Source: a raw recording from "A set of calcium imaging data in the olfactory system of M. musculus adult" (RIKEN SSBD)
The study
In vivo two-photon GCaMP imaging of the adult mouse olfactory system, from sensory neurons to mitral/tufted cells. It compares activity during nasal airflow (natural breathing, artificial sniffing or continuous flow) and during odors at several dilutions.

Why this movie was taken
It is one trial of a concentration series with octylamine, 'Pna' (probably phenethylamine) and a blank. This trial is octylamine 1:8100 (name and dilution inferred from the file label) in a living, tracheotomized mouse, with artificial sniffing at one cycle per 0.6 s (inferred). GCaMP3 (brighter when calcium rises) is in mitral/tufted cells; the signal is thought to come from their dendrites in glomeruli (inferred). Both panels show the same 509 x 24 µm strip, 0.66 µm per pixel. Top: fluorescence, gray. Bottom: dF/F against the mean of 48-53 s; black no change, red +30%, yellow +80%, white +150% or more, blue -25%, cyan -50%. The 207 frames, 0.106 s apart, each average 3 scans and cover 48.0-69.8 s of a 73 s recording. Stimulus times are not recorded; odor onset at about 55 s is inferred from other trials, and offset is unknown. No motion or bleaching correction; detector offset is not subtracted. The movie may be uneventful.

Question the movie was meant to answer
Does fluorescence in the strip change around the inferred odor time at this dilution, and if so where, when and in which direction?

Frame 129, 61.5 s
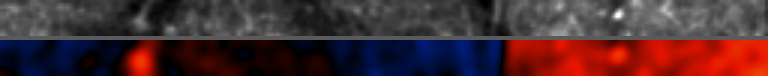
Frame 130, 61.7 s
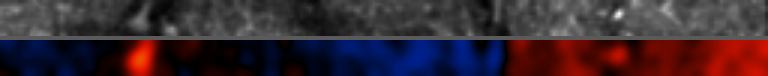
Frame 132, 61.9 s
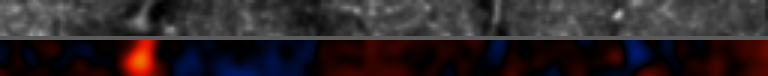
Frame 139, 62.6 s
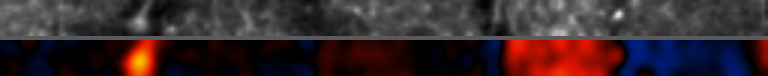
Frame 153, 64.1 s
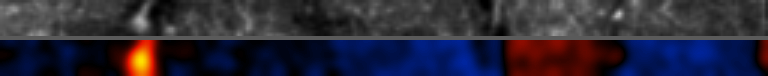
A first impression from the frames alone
One of two odor-excited glomeruli responds again after the main response collapses, at a shifted sniff phase. Seen: both right-hand glomeruli fall to near baseline by 61.9 s. The neighbour then rises to about 28% at 62.7 s, with sniff-paced peaks fading until about 64.5 s, while the right-end tufts sit about 10% low. Per the notes, its peaks now come roughly 0.2 s later in the 0.6 s cycle, aligned with the late patch instead of the mid-strip. Inference: residual octylamine acting as before should keep the old phase and would probably also touch the more strongly driven right-end glomerulus. An odor-off rebound, release from inhibition, or a switch to drive from another airflow phase fits better. Clearance could also shift phase if desorbing odor arrives late in each sniff, so a peripheral cause is open.

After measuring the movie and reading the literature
Glomerulus flips sniff timing late in odor response
In one mouse, one odor-sensing unit of the olfactory bulb ended all four odor trials, but not the no-odor trial, pulsing almost half a sniff later than before odor; only at the weakest dose did this look like a separate second response, and the cause is unknown.

The cause is not testable here: there is no sensory-axon, airflow or odor trace. What is seen is solid. At octylamine 1:8100 both right-hand glomeruli collapse by 61.9 s; after about one sniff near baseline the neighbour (N) rises to 0.29 dF/F at 62.7 s and pulses until 64.9 s, while the right-end glomerulus (R) stays slightly below baseline. One-cycle means confirm a second rise, 0.05 to 0.22. That discrete re-rise occurs in 1 of 4 odor movies.

The timing change is the general part. The sniff clock is 0.599 s and stable. Late N peaks fall at +0.21 to +0.23 s in 4 of 4 odor movies, against +0.01 s in the blank and -0.05 to +0.07 s in 65 odor-free windows; 30 of 30 N columns show it in each odor movie and none in the blank. Half a sniff is 0.30 s, so N has nearly inverted relative to R. Clipping, averaging and display do not produce it, nor does simulated in-phase residual odor.

Two measurements change the first reader's explanation. At 1:300 and 1:900 N's phase drifts before R falls, and with Pna the late phase appears, weakly, before offset. So odor-off rebound does not fit these three trials, although 1:8100 alone would allow it, since its phase holds until offset. And in the blank N responds more than R to what is probably trace odor, so R's silence does not exclude residual odor.

The simplest description is a slow second component, nearly opposite in phase, uncovered when the fast one stops (inference). It may arise in the bulb: tonic excitation clipped once per sniff, or mitral tufts replacing tufted ones, cells known to differ in phase. Against clipping by visible neighbours, N's late modulation is largest where R's and the mid-strip's sniff modulation is smallest. It may instead be peripheral, amine reaching receptors between airflow pulses. For that, R itself drifts to the opposite phase late at 1:300. Against it, the blank's weak response keeps normal phase. I put these at about 0.45 and 0.40.

The nearest paper opened, PMC13066794, reports anticorrelated post-odor activity in mitral/tufted glomeruli; what may be new is phase inversion within one glomerulus. The probable source paper was not readable and may plot it. Limits: one mouse, one glomerulus, one trial per condition. Imaging the axons in N with airflow and odor traces would decide.

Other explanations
1) Peripheral: amine lingering on mucosa or in tubing and reaching desensitised receptors between airflow pulses, about 0.40. For: longer-lasting at 1:300 and 1:900 (amplitude 0.05-0.06 at 69 s) than at 1:8100 (gone by about 65.4 s); at 1:300 R also drifts to -0.29 s at 68.8 s as it climbs above baseline, and at 1:900 to -0.12 s. Against: the blank's weak odor-time response in N (probably contamination; mean 0.09) is in phase, +0.04 to +0.07 s, without a late flip. The blank also shows R barely responding (0.02), so the first reader's argument that residual odor should also touch R fails.
2) Strict odor-off rebound or release from inhibition, about 0.10. For: main-movie timing, about 0.8 s after collapse, and phase constant until then. Against: pre-offset drift at 1:300 and 1:900, pre-offset late phase with Pna; N was excited, not suppressed, by octylamine.
3) Second odor pulse, about 0.02: R silent, phase wrong.
4) Motion, crosstalk, clock slip or display, about 0.03: stable L, sharp borders, 30/30 vs 0/30 columns. Simulated in-phase decaying odor and a saturating readout both give -0.02 s, not +0.22 s.

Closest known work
Nearest opened: PMC13066794. Same: mouse mitral/tufted glomerular dendrites active for seconds after odor; ON and OFF patterns anticorrelated, tentatively put down to release of inhibition. Differs: sniff phase did not appear in the passages returned for 'sniff' and 'respirat'; here one glomerulus is active during and after odor and its change can start before offset.
PMC7378796 (opened): tufted and mitral cells lock to different sniff phases; excitatory odor advances mitral spikes. Differs: single cells during odor, no inversion within a glomerulus after odor in what was read.
PMC8059884 (passages): glutamate input to these dendrites can outlast odor or build slowly. PMC6597857 (passages): inhalation-linked suppression in mitral/tufted cells, rare. PMC3610170 (passages): offset responses from sniff bursts, excluded here by the steady artificial sniff.
Iwata et al. 2017: not opened.
Left as possibly new: near-inversion of sniff phase inside one glomerulus, with onset before offset at higher dose.

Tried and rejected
Sniff-clock slip. Motion. Re-rise as phase shift alone (one-cycle means). Display clipping: white-clipped fraction at most 0.004 in N, phases unchanged without clipped pixels. In-phase decaying residue and saturating readout (simulation). Chance phase (65-window null). All a check. The raw data are excerpted (48-69.8 s) and averaged over 3 scans: 0.106 s samples give 5.6 per sniff, the same for all ROIs, so averaging cannot invert one ROI; the excerpt hides how long the late phase lasts. dF/F divides by a fixed positive baseline and cannot invert phase. Offset as a necessary trigger: rejected for 1:300, 1:900 and Pna, not for 1:8100. Change of tufts: no positive support for octylamine; Pna pattern correlation (-0.22) is uninformative because N barely responded during odor.

